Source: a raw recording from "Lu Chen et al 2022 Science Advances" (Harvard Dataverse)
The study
Six awake head-fixed mice were each recorded in six miniscope sessions: air, heat or von Frey filament to the face, with whiskers full or removed. A camera filmed behaviour; the authors' code scores stimuli, whisking and wiping. A separate set used fibre photometry.

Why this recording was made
It is the von Frey, whiskers-intact session of C57 mouse c2h5, on a wheel. A noxious hand-held 0.4 g filament was poked at the whisker pad (under 1 s) every 20-30 s; stimulus times were not deposited. Synapsin-driven GCaMP6f reports calcium in layer 2/3 of barrel cortex, around the C2 barrel (one-photon). Left: smoothed local dF/F, broad background changes subtracted; black = each pixel's 30th percentile, white = +6.3%. Vessel outlines there can come from motion or blood volume. Top right: raw fluorescence, half size. Bottom right: mouse camera; a tool or fingertip may enter; whisk cycles are not resolved. The 160 frames of 0.2 s (means of 4 at 20 Hz) cover 117.0-149.0 s of a 22-min session. Brain panels are rigidly motion-corrected. Camera sync is approximate; sub-second lags are unreliable. Pixel size unknown. The excerpt was not chosen for content and may be uneventful.

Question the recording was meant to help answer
How does layer 2/3 barrel cortex activity relate to facial stimuli and the mouse's behaviour, with and without whiskers?

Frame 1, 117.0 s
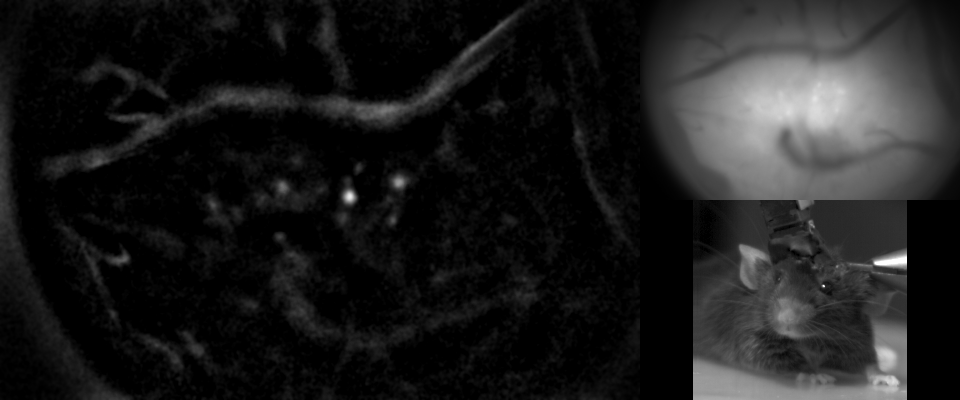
Layer 2/3 neurons of barrel cortex, around the column for whisker C2, are reporting their calcium through GCaMP6f while the mouse sits head-fixed and awake. Touch and noxious signals from the whisker pad travel through trigeminal ganglion and brainstem to thalamus, then to cortex; layer 2/3 cells receive much of this input by way of layer 4, along with whisker motor and arousal-related signals. Spikes open voltage-gated calcium channels, and GCaMP6f turns the calcium rise into fluorescence that outlasts the spikes by hundreds of milliseconds. In other studies these cells fire sparsely, so a filament poke may recruit only scattered neurons, and movement or wiping afterwards could recruit others.

At present the network is sparsely active: one compact, soma-sized spot is strong, a second nearby is moderate, and a few are faint, all within the brightly labelled area between the large surface vessels. The first is probably a neuron that has just fired, though one frame cannot show whether its calcium is rising or falling. The mouse crouches with both forepaws down and no filament evident at its whisker pad, so this looks like ongoing rather than poke-evoked activity. The signal along the vessels probably reflects blood volume or residual brain motion, not spiking.

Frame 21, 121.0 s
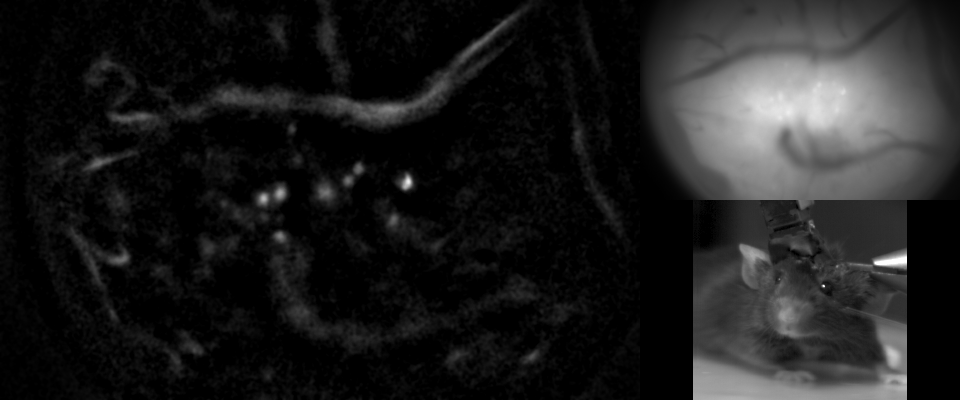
Layer 2/3 moves from brief, one-at-a-time firing to the joint recruitment of a small group as the mouse starts to whisk and move and the filament approaches. The neuron that was strongest at the start loses about half its signal in a little over a second, so it had indeed just fired. This is probably calcium being pumped out and unbinding from GCaMP6f. Other cells flare and fade meanwhile. By 119.4 s a drop-shaped neuron just beside the earlier moderate one brightens sharply, before any visible movement, and stays high for over a second, which suggests a burst.

From 120.4 to 121.0 s several more somata brighten. The whiskers, sharp and still until 119.8 s, blur from 120.0 s, the trunk and forepaws begin to shift, and a thin straight filament comes in beside the cheek at 120.4–120.8 s. Whisking, movement, arousal, sight of the tool or its brushing long whiskers could therefore each drive the group, and loose sync prevents ordering them.

The raw fluorescence also brightens broadly on the flank nearest the new cells, by about a tenth of its displayed level. This is probably summed calcium in neuropil and out-of-focus cells, which the local dF/F subtracts.

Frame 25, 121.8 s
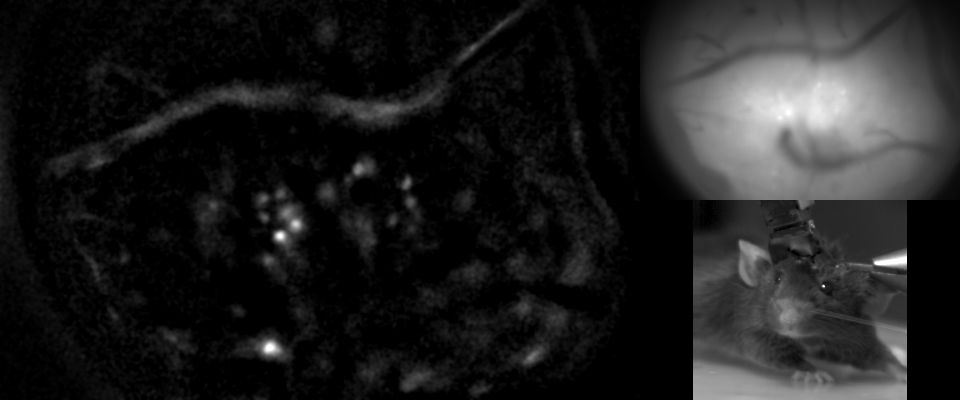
Layer 2/3 hands activity from one set of neurons to another, and a second region joins in, as the filament reaches the whisker pad. Its tip arrives beside the snout at about 121.4–121.6 s. Close to the pair that led at 121.0 s, one neuron dips and then brightens sharply from 121.6 s, joined by its neighbour. A more isolated cell beyond the cluster, silent until 121.4 s, climbs over three frames to become one of the strongest, as expected if spikes add calcium faster than it is cleared. The earlier pair and the drop-shaped cell fade.

In raw fluorescence the far side of the field brightens by about 8% of its displayed level between 121.2 and 121.6 s, while the flank that rose with the first movement dims. A wave of calcium in neuropil and out-of-focus cells is the likeliest source. It would also leave the curved vessel standing out dark and produce the diffuse patches around it.

Light touch is thus a good candidate for both the broad and the cellular changes. The forepaws still shift and the whiskers are blurred, however, and the filament stays straight, so the moment of contact cannot be timed. No wipe is visible.

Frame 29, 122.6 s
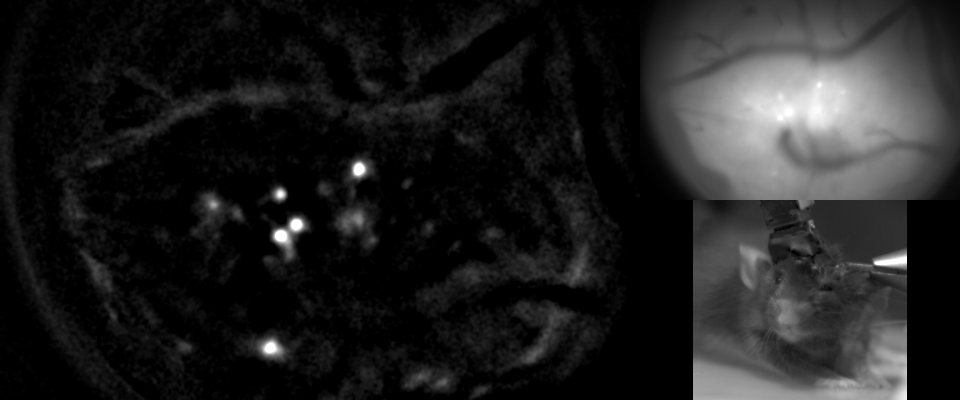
Layer 2/3 concentrates its activity in a few strongly firing neurons as the filament is pressed into the whisker pad. It rests against the pad through 122.2 s and bows under load at 122.4 s, the clearest sign yet of a poke. The eye on that side narrows to a slit in the same frame, and by 122.6 s the filament is withdrawing and the trunk and nearby forelimb blur with movement. This is probably a protective response through brainstem circuits, which need no cortex; no wipe is clear.

The adjacent pair and a neuron near the large vessel reach the display ceiling by 122.0–122.2 s, continuing rises that began as the tip arrived. Light contact or ongoing movement may therefore drive them, rather than the full load. Another cell dips and then brightens mainly at 122.4–122.6 s, making it a better candidate for a response to the poke or reaction. The isolated cell stays high, while a group farther across fades, so recruitment remains selective.

The raw fluorescence on the far side climbs further at 122.4–122.6 s, so a broad population is probably joining these cells. Part of the large vessel turns dark, from blood volume or contrast with the brighter tissue.

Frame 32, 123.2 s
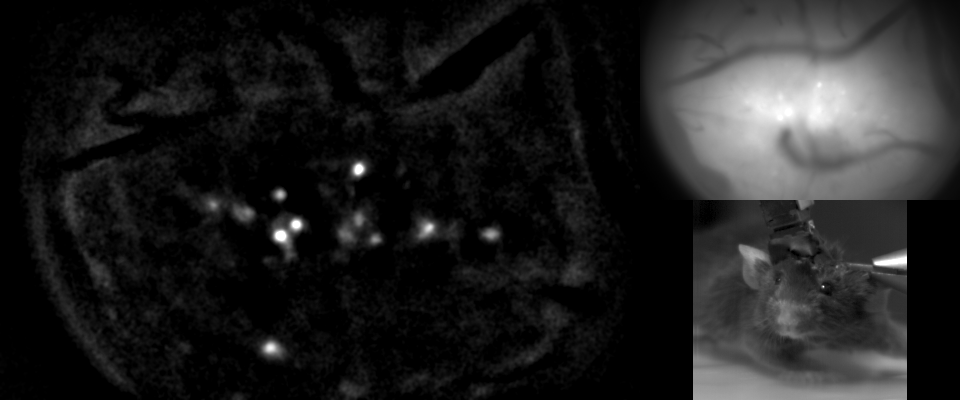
Layer 2/3 answers the poke with a broad, brief surge, then recruits a second set of neurons while the mouse moves vigorously. The raw fluorescence peaks at 122.8 s, with the far side about a fifth above its resting displayed level, then falls quickly. The opposite flank catches up by 123.2 s. This probably reports calcium in neuropil and out-of-focus cells, reaching different parts of the field at different times.

Two cells on the far side, barely active at 122.6 s, appear at 122.8 s and strengthen by 123.0 s; another beside the main cluster brightens mainly at 123.2 s. With the filament already gone, these later rises fit movement, arousal or self-generated whisker input better than a direct touch response, which GCaMP6f would normally show within a frame or two. Delayed pain-related activity and loose camera sync leave this open.

The isolated cell and one of the adjacent pair dim, probably as their calcium is cleared. Its partner and the neuron near the large vessel stay near the display ceiling, which hides whether they still spike. The eye reopens by 122.8 s, so the closure was brief and blink-like. The trunk and paws blur as the body lowers, probably in running or a lurch; no facial wipe is visible.

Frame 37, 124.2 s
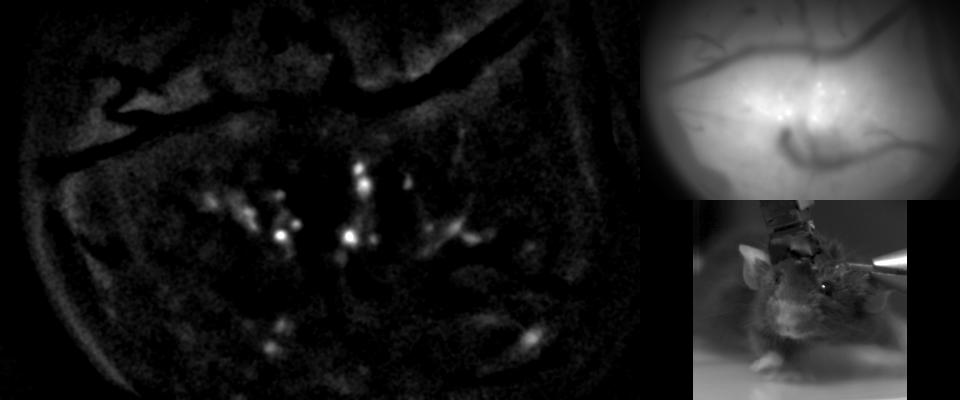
Layer 2/3 keeps replacing its active neurons while the mouse runs, more than a second after the poke. One cell in the middle of the labelled area climbs over 123.2–123.8 s, suggesting repeated spiking. A neuron touching the bright one near the large vessel is only a hint at 123.8 s, then strong at 124.0 s, as a short burst would produce. Its older neighbour fades, as do one of the adjacent pair and the isolated cell, probably as calcium is cleared.

The forepaws appear in changing positions across successive frames, which supports running over a single lurch. With the eye open and no filament or wipe evident, the late recruits fit locomotor, arousal or whisking-related input better than direct touch, though delayed pain-related activity remains possible.

The large vessel darkens along more of its length over about a second. This may be dilation or greater blood volume, which follows locomotion in other studies, but brain motion could also do it. It makes the streaks on the far side and the elongated patch near the curved vessel doubtful as spiking.

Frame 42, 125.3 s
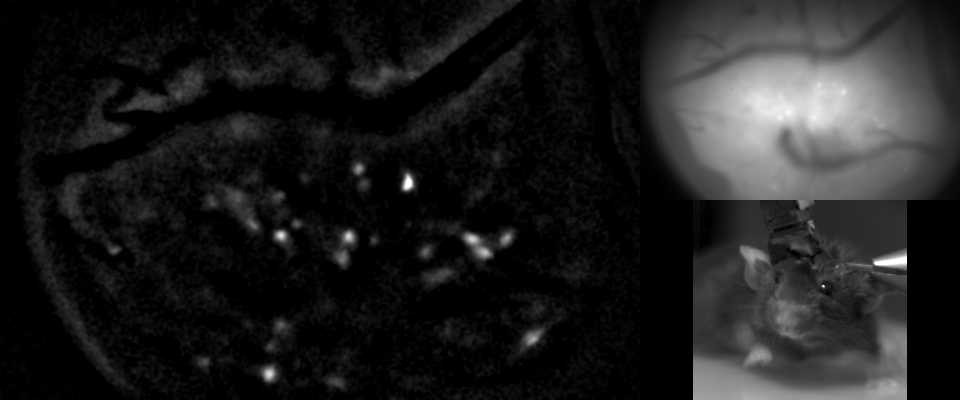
Layer 2/3 activity keeps moving between neurons while the mouse runs on, two to three seconds after the poke. The drop-shaped neuron, set apart from the pair near the large vessel, climbs from faint at 124.2 s to the display ceiling by 124.6–124.8 s. It is the same cell that burst at 119.4 s, before any movement, so it is not tied to the poke or to running. In raw fluorescence it peaks at about 124.8 s and is already falling by 125.3 s, so a single burst explains it and the plateau is mostly display saturation. Meanwhile the pair fades, its later recruit fastest, as expected when spiking stops and calcium is cleared.

On the far side, the streaks I doubted earlier partly resolve into compact spots with staggered timing: one peaks at 124.6–124.8 s, a neighbour follows, and another strengthens by 125.3 s. That favours separate neurons there, though the elongated patch nearer the edge stays uncertain. Well away from the main group, another cell brightens from 124.8 s.

The forepaws keep changing position, with the eye open and no filament or wipe evident, so running, arousal or whisking remain the likelier drivers. The large vessel stays dark.

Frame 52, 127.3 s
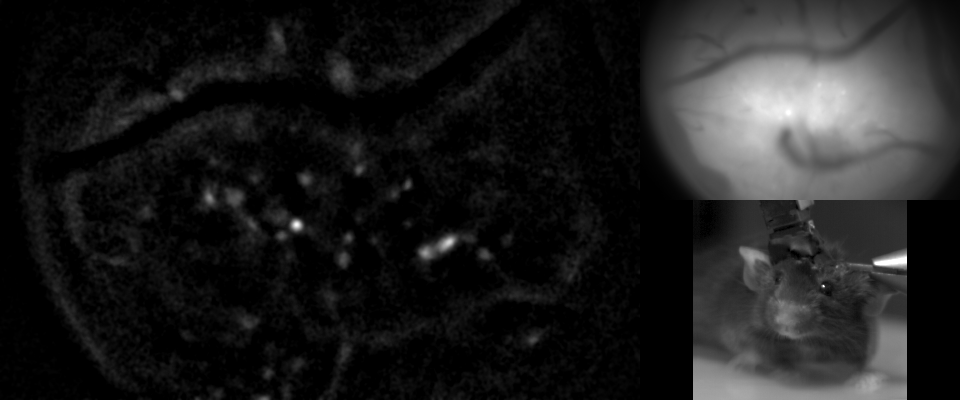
Layer 2/3 lets most of its earlier recruits fall quiet while one neuron takes over, three to five seconds after the poke. That cell, in the main cluster, is faint at 125.3 s, builds through 125.9 s, reaches the display ceiling by 126.3 s and dims only slightly by 127.3 s, which suggests a burst and then sustained spiking. Another cell is strong at 125.7 s and nearly gone by 126.9 s, more like a brief burst. The drop-shaped neuron declines over about 1.5 s, as do the isolated cell away from the group and much of the far-side cluster, probably as calcium is cleared.

A band appears on the far side by 126.7 s and resolves into two spots by 127.3 s. It could be neighbouring cells, but faint vessel outlines appear at the same time, so brain motion or a blood-volume change may contribute. The large vessel's dark outline also narrows, perhaps as dilation recedes.

The forepaws keep changing position with no filament or wipe evident, so running continues and its end cannot explain the fading.

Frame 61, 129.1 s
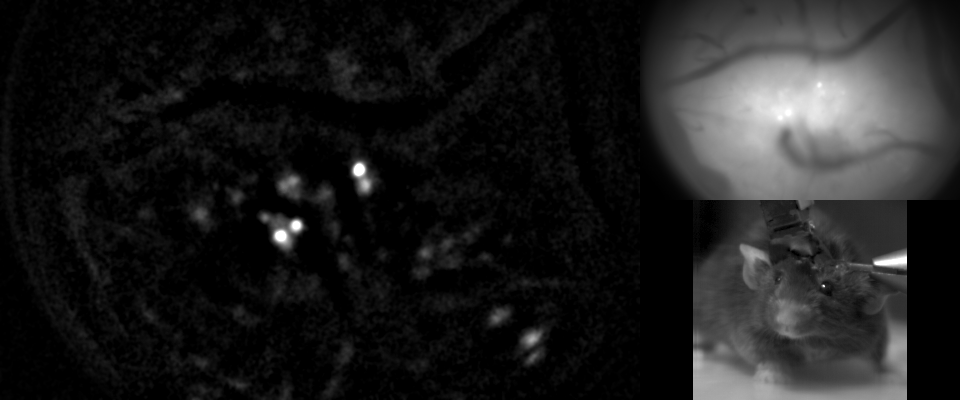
Layer 2/3 renews its firing in a few neurons about six seconds after the poke, rather than continuing to quieten. They are the same cells that led around the poke. The neuron near the large vessel is faint at 127.9 s and reaches the display ceiling by 128.5–128.7 s. In the adjacent pair, the recently dominant neuron dims until 128.3 s while its partner takes over; by 129.1 s both are very bright. The dip and return suggest calcium clearance followed by a new burst. These cells also stand out in raw fluorescence, which favours spiking over background change. Their return without a poke means that their earlier rise need not have been a response to it. Two or three spots well away from the cluster strengthen from 128.3 s.

The far-side pair stays bright at 127.9 s after nearby vessel outlines have faded, making neurons likelier than motion, then declines. With no filament or wipe evident and the forepaws still changing position, locomotor, whisking or arousal-related input is probable. By 129.1 s the mouse holds its trunk differently, and the large vessel's dark outline thins while the outer rim changes, so brain motion may contribute to the diffuse patches.

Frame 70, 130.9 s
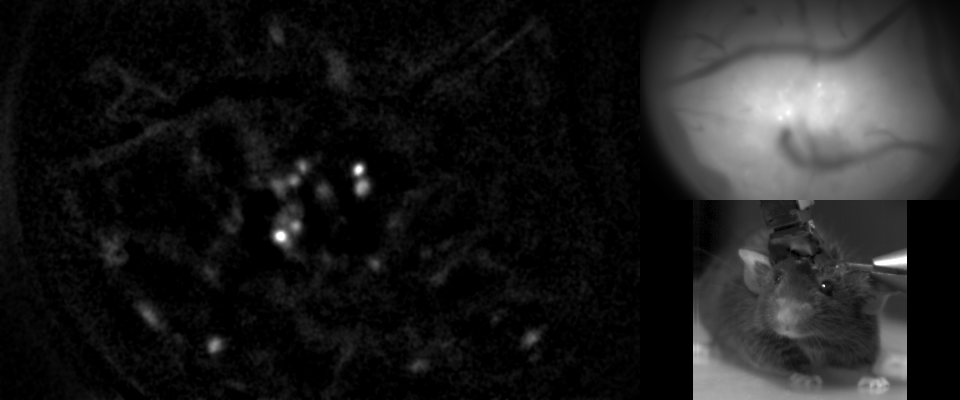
Layer 2/3 recruits a few more neurons as the mouse stops running, then mostly declines. The forepaws blur at 129.5 s, then stay almost still from 129.7 s, with no filament or wipe evident. Two neurons burst at about 129.3 s, one touching the cell near the large vessel and one above the main cluster, and both then fade. They fire at the end of the run, so slowing, whisking or arousal could drive them.

The cell near the large vessel looks steadily bright, but in raw fluorescence it peaks at 129.1–129.3 s and has lost nearly half its signal by 130.9 s, as calcium clearance would produce. The leading cell in the main cluster falls more slowly, so it probably keeps spiking for a while, although it may be saturated. Its neighbour dims and the far-side pair fades.

Well away from the cluster, a compact spot absent at 129.9 s peaks at 130.5 s and is already dimming by 130.9 s, a brief burst from a cell that last fired at 118.2 s.

From 129.9 s the large vessel's dark outline shortens and bright edges appear beside it. Falling blood volume after running could do this, which makes the diffuse patches emerging within the cluster doubtful as spiking.

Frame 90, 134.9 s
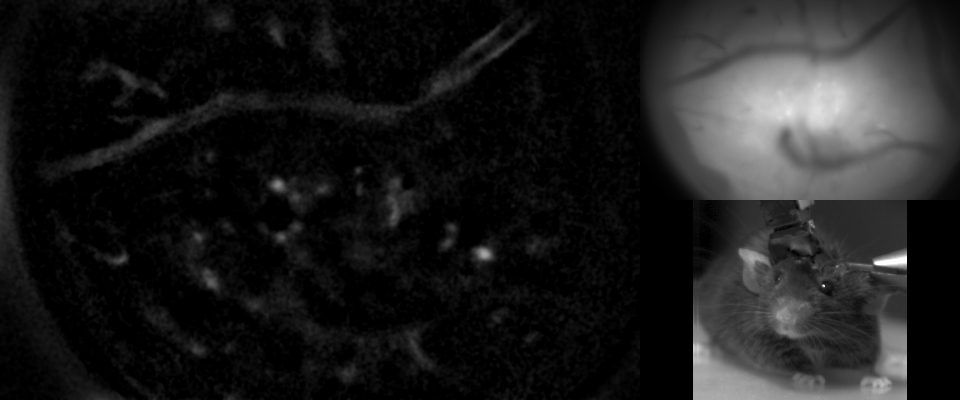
Layer 2/3 fires two new bursts after the mouse has stopped running, then quietens over these four seconds of rest. One cell in the main cluster jumps to the display ceiling by 131.5 s. Its raw fluorescence peaks at 131.7–131.9 s and halves by about 133.3 s, so one burst of under a second, followed by clearance, is enough. A cell beside the drop-shaped neuron flares at 131.5 s and is mostly gone a second later. Neither needs stepping or a poke. The former leader and the cell near the large vessel fade to faint remnants by 134.9 s, and the cluster's spots weaken in raw fluorescence. Farther out, one neuron brightens around 132.3 s, dims, then is bright again at 134.9 s, suggesting a second burst.

The forepaws stay planted, with no filament or wipe evident. Whiskers stand out more sharply from 132.3 s, so whisking may have outlasted running and then subsided, reducing drive.

The large vessel turns from dark to bright along its length by 133.5 s, and the curved vessel brightens briefly. Falling blood volume after running, letting more light through, is now likelier than simple sideways motion, though a focus shift remains possible.

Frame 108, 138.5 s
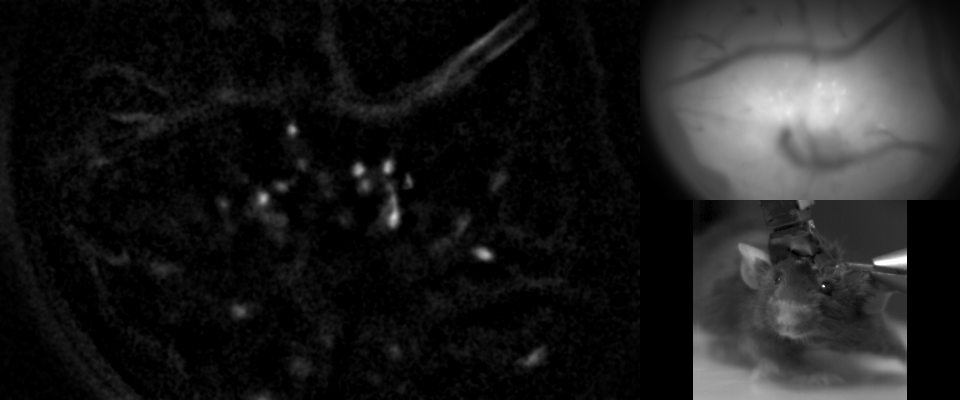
Layer 2/3 produces a joint burst while the mouse rests, then spreads activity to other neurons as movement resumes. At 135.1–135.9 s at least three cells rise together: the later recruit of the pair near the large vessel, the cluster cell that burst at 131.5 s and a neuron on the far side. The first is the largest and sits at the display ceiling until 136.7 s, but its raw signal peaks at 135.9 s and then halves in about a second, so the spiking was brief. With forepaws planted, whiskers sharp and no filament evident, this event needs no running, visible whisking or poke.

By 137.9 s the whiskers and forepaws blur, and by 138.5 s the trunk does too. The drop-shaped neuron rises from 137.3 s, slightly before obvious movement, but loose sync prevents ordering them. At 138.5 s several more somata are active, among them the older cell near the large vessel. Its partner persists beside it as a faint spot, so the two are distinct neurons, not one displaced by motion. The flank that brightened with the first movement brightens again, this time before any filament, making whisking, locomotion or arousal its likely drive.

The large vessel's bright outline fades along one end at 138.5 s, from motion or early refilling with blood.

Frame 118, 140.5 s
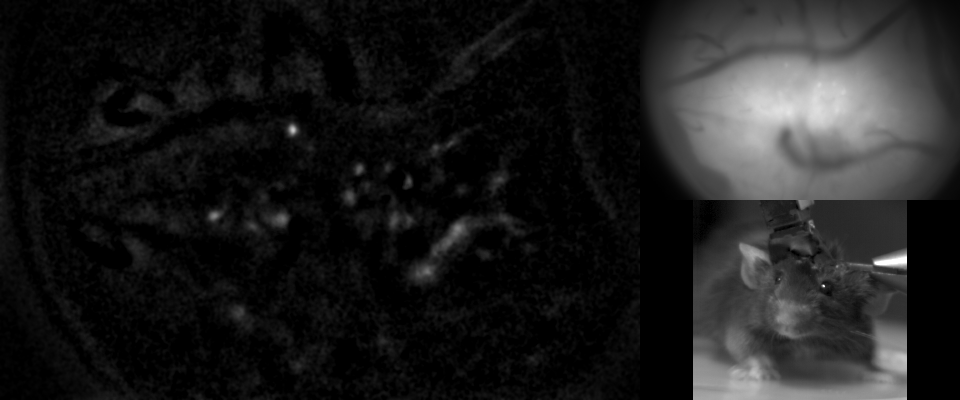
Layer 2/3 keeps passing activity between neurons as running continues, with most responses short-lived. The drop-shaped neuron, dim at 138.5 s, returns to the display ceiling by 138.9 s, its second flare within a second. The dip between them was faster than its other declines, so brain motion or a brighter local background may have exaggerated it. It then fades from 139.3 s, as expected for a burst followed by calcium clearance. Much of the group fades with it, although the paws are still changing position, so locomotion does not hold these cells active. The neuron that was strongest at 117.0 s flares at 140.1 s and dims by 140.5 s. A small cell hugging the large vessel, separate from the earlier pair, flares at 138.7 s and again at 140.5 s.

The movement-associated flank keeps brightening in raw fluorescence until about 139.1 s, while the far side hardly changes, so running alone engages the field unevenly.

From 139.1 s the large vessel's bright outline gives way to dark along part of its length. This recurs within seconds of running onset, supporting dilation or refilling with blood. The band beside the curved vessel at 140.5 s is probably vascular or motion-related.

No wipe is visible; a thin straight line near the cheek at 140.5 s is probably the filament approaching.

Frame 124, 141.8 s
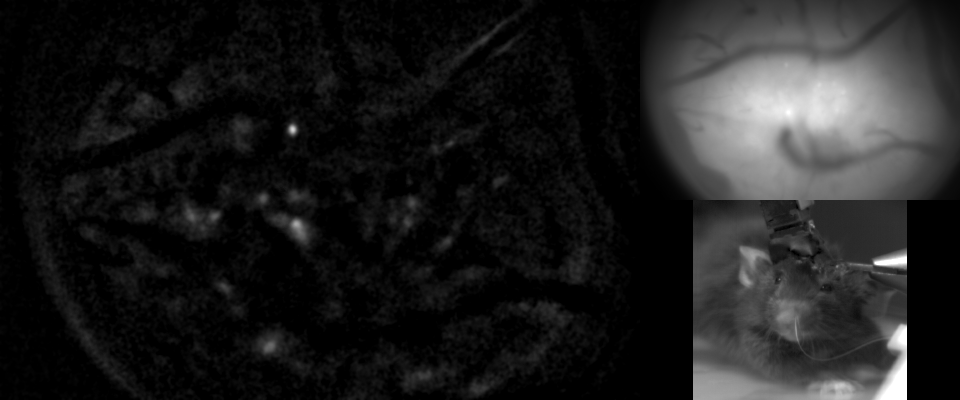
Layer 2/3 partly repeats its earlier response as a second poke reaches the whisker pad, about 19 s after the first. The filament advances to the snout by about 140.9–141.2 s and bows from 141.6 s into a deep loop at 141.8 s. The eye narrows from 141.6 s, as the bending starts, probably a protective response.

The isolated cell beyond the cluster, silent since the first poke's aftermath, builds from 141.4 s, and one of the adjacent pair that fired around that poke flares by 141.6–141.8 s. Their return makes both better candidates for touch- or poke-related firing, the isolated cell especially, since the pair also fired without a poke. The small cell hugging the large vessel rebounds at 141.8 s, but it had flared twice before contact. Two other neurons brighten at 140.7–140.9 s, then fade, as brief bursts would, while the changing paw positions show running continues.

In raw fluorescence the far side, almost unchanged by running alone, climbs by about 8% of its displayed level between 141.2 and 141.8 s. This is probably broad calcium in neuropil and out-of-focus cells. It leaves the curved vessel dark by contrast and may explain why the band beside it fades. No wipe is visible yet.

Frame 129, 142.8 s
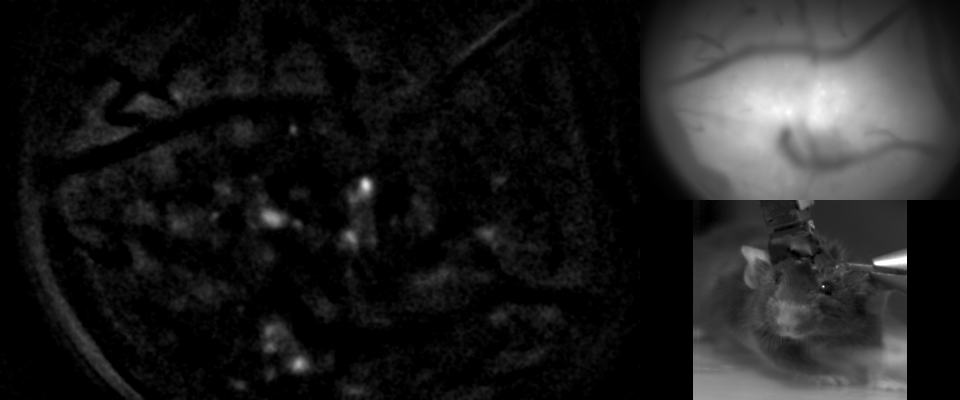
Layer 2/3 again produces a broad, brief surge and then passes activity to other neurons in the second after the poke. The raw fluorescence on the far side peaks at 142.2 s, about a fifth above its displayed resting level as after the first poke, and halves by 142.6–142.8 s. The opposite flank climbs again by 142.8 s. The order resembles that after the first poke and probably reflects broad calcium in neuropil and out-of-focus cells, first around the poke and then around the reaction.

The small cell hugging the large vessel fades once the filament is gone at 142.0 s, but its earlier flares during running mean it cannot be tied to the poke. The main-cluster cell that flared also dims, while another takes over by 142.6 s. Next to the isolated cell, a second spot appears by 142.4–142.6 s and a third is strong at 142.8 s, when the later recruit of the pair near the large vessel also brightens sharply. These late rises fit movement, arousal or self-generated whisker input better than direct touch, though delayed pain-related activity remains possible.

The eye stays narrowed at 142.0 s and is wide open by 142.4 s, while the trunk and forepaws blur in vigorous movement; no facial wipe is evident. Vessel outlines flicker with the surge, so changing contrast, perhaps with motion, is likelier than dilation.

